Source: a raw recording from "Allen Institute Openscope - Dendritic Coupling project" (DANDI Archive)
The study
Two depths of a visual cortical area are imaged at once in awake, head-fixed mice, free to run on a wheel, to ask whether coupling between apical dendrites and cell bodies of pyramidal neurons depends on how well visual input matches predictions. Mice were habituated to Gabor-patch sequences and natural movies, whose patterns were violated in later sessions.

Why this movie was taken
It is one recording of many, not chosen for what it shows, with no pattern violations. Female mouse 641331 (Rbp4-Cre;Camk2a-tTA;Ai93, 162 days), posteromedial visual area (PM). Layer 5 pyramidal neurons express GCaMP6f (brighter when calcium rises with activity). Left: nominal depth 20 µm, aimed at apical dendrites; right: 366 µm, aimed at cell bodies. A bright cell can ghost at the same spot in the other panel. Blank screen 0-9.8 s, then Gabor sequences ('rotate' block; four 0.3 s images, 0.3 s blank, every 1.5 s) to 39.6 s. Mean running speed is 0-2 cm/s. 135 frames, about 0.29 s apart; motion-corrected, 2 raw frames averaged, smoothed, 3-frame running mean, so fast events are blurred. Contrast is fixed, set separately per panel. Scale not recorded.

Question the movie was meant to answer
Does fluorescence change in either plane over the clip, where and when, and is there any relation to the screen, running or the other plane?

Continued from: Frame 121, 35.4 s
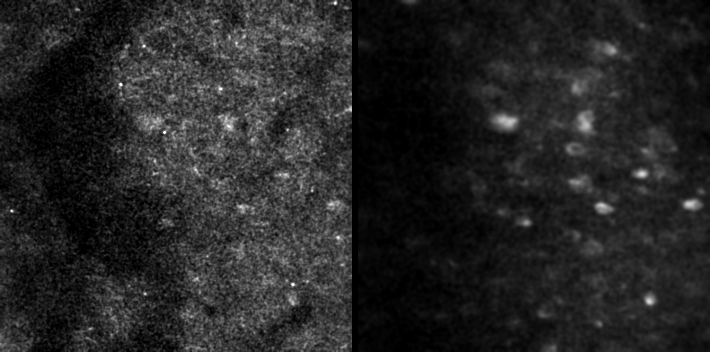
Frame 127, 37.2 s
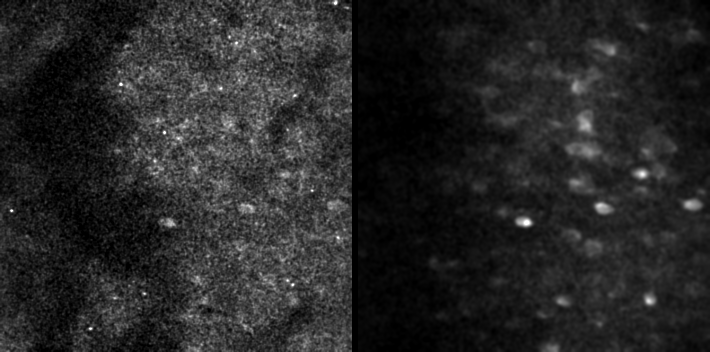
Activity passes from the diffuse dark-side neuron to the compact layer 5 neuron beside the dark territory. The diffuse soma dims from 35.7 s and is nearly lost by 36.6 s, so firing probably stopped and calcium cleared; its superficial patch fades too, supporting a ghost. The compact soma starts up by 36.3 s, about 1 s after the expected eighteenth onset, then approaches saturation and stays bright to 37.2 s, probably from repeated spiking. This is the cell that flared at 10.3, 16.2 and 21.3 s. Its delay now matches the 21.3 s event, but other rises came about 0.2–0.5 s after onset and many sequences drew none, so it shows no fixed, reliable response.

A second soma emerges against a ring-shaped cell in the central column from 36.6 s, while the ring itself changes little, and a small low soma rises alongside. The low soma is up before the nineteenth onset, expected near 36.8 s, and the other rises around it, so spontaneous firing fits at least as well as stimulus drive.

The compact cell's superficial twin grows in step, again probably a ghost. The strand that lit at its two strongest bursts brightens only weakly, as might a tuft that follows the soma incompletely.

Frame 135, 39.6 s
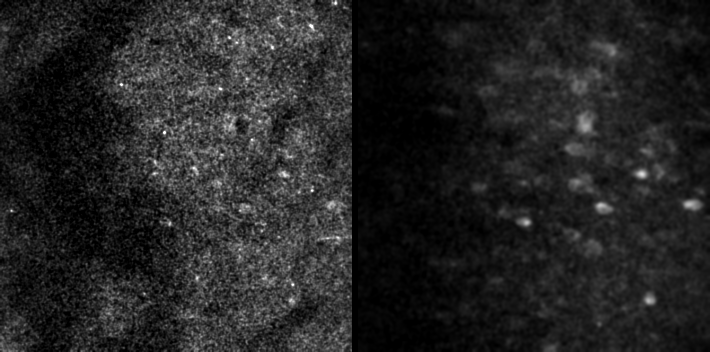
The layer 5 population quiets as the clip ends. The compact neuron beside the dark territory stays near saturation to 38.1 s and dims markedly by 38.7 s, probably because firing stopped and calcium cleared; its superficial twin fades with it, as a ghost would. The small low soma is nearly gone by 38.1 s, and the soma against the ring-shaped cell fades too. The twentieth Gabor onset, expected near 38.3 s, is followed by only two faint dark-side somata by 38.7–39.0 s, again arguing against a general onset response.

Short mid-plane superficial strands show at 37.5–38.1 s and fade by 38.4 s, while a thin field-edge process and an upper strand emerge by 39.3 s with no soma flaring beneath. The final frame averages fewer raw frames, so its extra crispness is not biological.

Overall, somatic activity is sparse and shifting, with rises spread evenly through the Gabor cycle rather than locked to it. Two superficial strands lit twice each with a particular soma, at 16.5 and 21.8 s and at 25.7 and 30.4 s, away from its ghost; these are candidates for dendrite-soma coupling, not proof. The slow walk at 10–14 s overlaps the first Gabors, so a running effect can be neither shown nor excluded.

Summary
Layer 5 pyramidal neurons in PM have deep cell bodies, and apical dendrites that branch in a tuft near the surface; GCaMP6f reports calcium entering with their activity. In this clip somatic activity was sparse and kept changing hands. Under the blank screen one soma burst by 0.6–1.2 s and recovered by about 7 s, with only weak events elsewhere. Near 10.3 s, about half a second after the Gabors began, a few scattered somata brightened. Events were then more frequent, and several cells fired repeatedly: a compact dark-side neuron (10.3, 13.3, 16.2, 21.3, 25.1, 34.5, 36.3 s), an upper-edge neuron (13.9, 25.7, 30.4 s) and an upper central one (11.2, 13.6, 20.1, 26.0 s). Each event probably reflects a short spike burst followed by calcium clearance. The diffuse neuropil swung by about a tenth in both planes together, and thin superficial neurites lit briefly on top of it. By 39.6 s the population was quiet again.

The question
The movie answers this partly. Fluorescence clearly changes in both planes: deep somata flare individually, thin superficial processes come and go (13.9, 26.0, 35.1 s), and diffuse neuropil rises and falls over seconds, cresting at 10.6 and 13.9 s. A simultaneous V1 recording from this mouse shows much the same slow swings (correlation about 0.75–0.8), so they are probably a brain-wide state or partly optical, not local to PM. For the screen, somatic rises came at about 0.6 per second in the blank and 2.2 per second afterwards among the same cells, but their times were spread evenly through the 1.5 s cycle; locking of a small share would have been missed. For running, the fastest spell (2 then 1 cm/s, 10–14 s) coincides with the first Gabors, so stimulus and arousal cannot be separated. Between planes, most matches are superficial patches copying bright somata, best explained by ghosting. Two strands away from any ghost are possible exceptions.

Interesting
First, a superficial strand beside the dark territory lit at 16.5 and 21.8 s, both times the compact dark-side neuron saturated, and a strand at the upper edge lit at 25.7 and 30.4 s with two of the upper-edge neuron's three bursts. They could be tuft branches of those cells. In V1 layer 5, almost all tuft events also appear in the soma, while about 40% of somatic events fade before the tuft (PMC6974354), which would fit strands that follow only some bursts. Confidence is low to moderate, because many processes were compared. Tracing them through a z-stack, with ghost subtraction, would test this.

Second, the upper-edge neuron's three bursts each began about 0.8–1.0 s after a sequence onset, which could mean tuning to a late image; the compact dark-side neuron's delays ranged from 0.2 to 1.1 s. Confidence is low; many aligned repeats with shuffled image order would test it.

Third, the touching central pair fired separately (lower cell at 21.0, upper at 24.2 s), which could reflect different inputs despite proximity. I am fairly sure of the separate timing, though their light overlaps. Demixed traces and tuning curves for each cell would test this.

